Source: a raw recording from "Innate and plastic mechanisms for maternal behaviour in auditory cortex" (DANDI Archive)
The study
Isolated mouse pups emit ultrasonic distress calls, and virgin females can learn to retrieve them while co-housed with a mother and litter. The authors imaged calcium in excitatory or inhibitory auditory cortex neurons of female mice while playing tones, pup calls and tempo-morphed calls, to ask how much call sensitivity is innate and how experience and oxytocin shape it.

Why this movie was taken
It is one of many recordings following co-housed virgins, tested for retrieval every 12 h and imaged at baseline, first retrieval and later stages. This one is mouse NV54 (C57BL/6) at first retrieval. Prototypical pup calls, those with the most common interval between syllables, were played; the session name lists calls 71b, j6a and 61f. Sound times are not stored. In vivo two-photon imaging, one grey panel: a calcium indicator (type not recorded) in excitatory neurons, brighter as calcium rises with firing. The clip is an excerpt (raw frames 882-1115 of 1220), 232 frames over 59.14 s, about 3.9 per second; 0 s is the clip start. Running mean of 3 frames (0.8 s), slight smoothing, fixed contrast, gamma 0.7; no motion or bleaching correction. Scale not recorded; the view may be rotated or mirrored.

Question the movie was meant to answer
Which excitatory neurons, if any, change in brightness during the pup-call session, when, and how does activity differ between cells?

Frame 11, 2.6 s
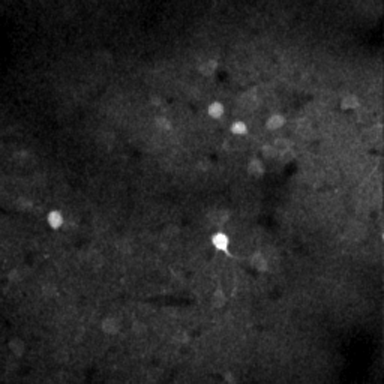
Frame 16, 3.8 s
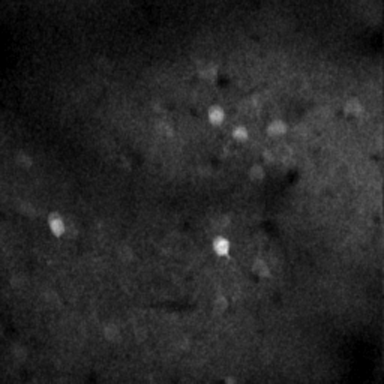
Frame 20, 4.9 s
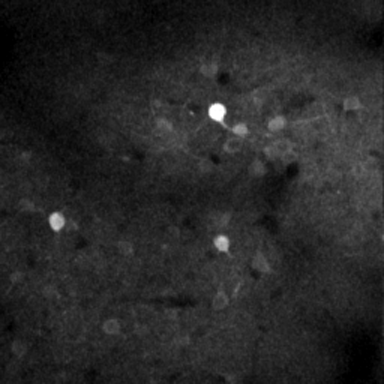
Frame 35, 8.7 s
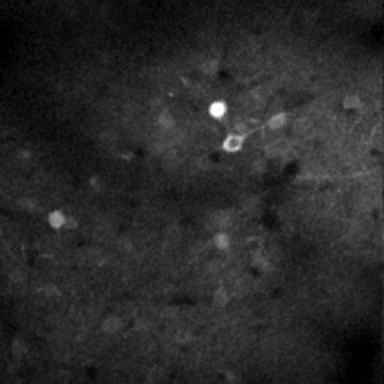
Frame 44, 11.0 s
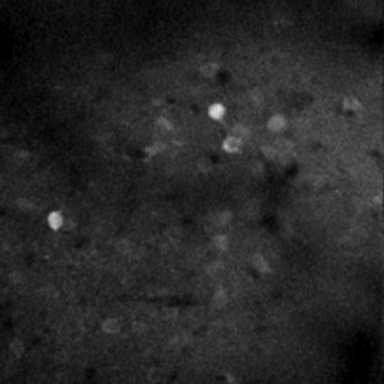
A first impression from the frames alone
Remote neurites light up repeatedly with one neuron's bursts. Seen: the thin diagonal neurite is visible in the partner's bursts near 21.8, 32.0 and 52.2 s and is weak or absent in most other sampled frames. The branched neurite beside the lower vessel is recorded in the notes with the partner's peaks near 0.5, 21 and 31 s. In the same frames a proximal process on the partner's far side is bright. The very bright neuron beside it is dimming each time, so a general rise in excitability is a poor explanation. Known: backpropagating spikes load dendrites with calcium and axons can also carry calcium signals. Inference: these are distant branches of the partner that leave the plane and re-enter it, or they belong to an out-of-plane cell sharing its input. If they are its branches, some apparent population events in this field are really one cell counted several times.

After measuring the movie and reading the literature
Distant branches fire with a neuron, then alone
Thin branches far from one auditory cortex neuron lit up with most of its bursts in this movie, but in a second recording of the same field the clearest set once lit up without it and twice stayed dark when it fired, so that set probably belongs to a hidden neighbour; why the two often fire together is untested.

First, what is missing. Only tracing through depth would prove which cell owns these branches, and only sound times would show why they fire together. Neither exists here. The paper could not be opened.

A cortical neuron's dendrites load with calcium when it fires, so branches that brighten with a cell body are naturally suspected of belonging to it. The branches the first reader saw are real. One neuron, the "partner", bursts four times; the diagonal neurite clearly joins three and the branched neurite by the lower vessel joins three.

The reader left two readings open: branches of the partner, or a hidden cell sharing its input. A second recording of the same field, aligned at r = 0.977, separates them for the diagonal. Over both clips it joins 4 of 7 separate partner bursts, and 2 of its 6 peaks come without one. The telling case is a single event at 57.6 s: the diagonal and two companion strips, which converge away from the partner, reach 5.8 to 10.9 SD while the partner's body fades and the outer half of its near process stays at 0.2 SD. At two earlier partner bursts the diagonal was dark. A hidden neighbour is the likeliest owner, at about 80%.

Some measurements go the other way. The partner held a weak plateau until just before that event, and the inner half of its near process brightened then, probably because another process crosses it. No hidden soma was found. The branched set is undecided: two of its strips still follow the partner in the second clip, yet it nearly skips one burst and has its own hub.

Could processing have made this? The 0.8 s running mean blurs lags and could make near-coincident events look simultaneous, so lags are not used as proof. It cannot light three strips while a visible soma fades, and the lone event is as strong without registration (11.2 SD). Motion correction does matter for the third burst here. A single plane hides where branches join, and small focus shifts could explain missing responses, though not the lone one. The excerpts, about a minute each, leave counts small.

Why they co-fire is untested. The partner's sharp rises cluster at one point of a 10.24 s cycle in both clips, 6 of 7, as a repeated sound might cause, but the period was chosen after the fact, the field shows no such rhythm, and the diagonal also fires off this clock.

That one cell's branches can be counted as several, and that independent ones can be wrongly merged, is already in print (PMC12121936). What remains is one instance: a correlation of 0.74 in a one-minute clip that a second clip weakens.

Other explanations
1. The diagonal set is the partner's own branch (about 15%). For: 4 of 7 bursts shared, and a weak partner plateau just before the lone event. Against: three strips fire at full strength as the soma falls. A private dendritic event is possible; branch-specific transients were under 3% between tuft branches of V1 layer 5 cells (PMC6974354), but this cell type and layer are unknown. Silence at two bursts is weak evidence, because attenuation or a small focus shift could cause it.
2. The branched lower set and the two short pieces are the partner's branches (about 30%, undecided). For: 3 of 4 or 4 of 4 bursts here, mostly without delay; two branched strips still correlate with the partner in rec_15981100 (0.46, 0.36, shift p below 0.005). Against: own hub; burst 4 only 2.2-4.2 SD; at or below 2 SD at the 1.8 s burst; one strip at 4.6 SD near 57 s.
3. The branched set belongs to the soma at (257,167) (about 10%). For: bright at 0 s with a faint process toward it. Against: silent at bursts 2 and 3, and the process trace shows nothing.
4. Focus, motion or registration artefact (about 5%). See the check in the full report.
5. Chance overlap of unrelated cells (about 15%), as only seven bursts were counted. It is one form of 'another neuron' and overlaps the main explanation.

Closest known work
Nearest: PMC12121936 (opened, passages). One neuron's branches can leave and re-enter the plane and be counted as distant ROIs; it groups ROIs by correlation (about 0.8) and warns against grouping independent ones. Same: the over-counting worry and its reverse. Left as new: only this instance, a diagonal set that follows one auditory cortex neuron at r = 0.74 in one clip and parts from it in another.
PMC6974354 (opened, passages): same-neuron tuft branches correlate 0.92-0.96, one branch of another neuron 0.13; fewer events toward the tuft. Differs: V1 layer 5, traced cells.
PMC6664352 (opened, passages): review of somatic, dendritic and axonal signals; background.
PMC9233502 (not opened, abstract): sound-evoked calcium in auditory cortex layer 2/3 dendrites.
PMC8387235 (opened, passages): related maternal study; passages read do not bear on neurites.

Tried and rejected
Haze and dim-soma ROIs at the convergence point: no rise at partner bursts, so the hidden soma is not demonstrated.
Field-wide folding at 40 frames: no common rhythm in five clips (vector length 0.08-0.26). Bright, ring and left cells do not share the partner's phase.
Small neurite onsets in rec_15981100 from a relative threshold were mostly noise and are not used.
24 h movie: whole-frame r 0.48, local r 0.73, different depth. A presumed partner there bursts with no clear diagonal response (one 4.5 SD peak without it), but the branches may simply be out of plane.
Tests needed but not possible here: a z-stack to trace the branches, sound times to test shared drive, and all 1220 raw frames for a full event count.

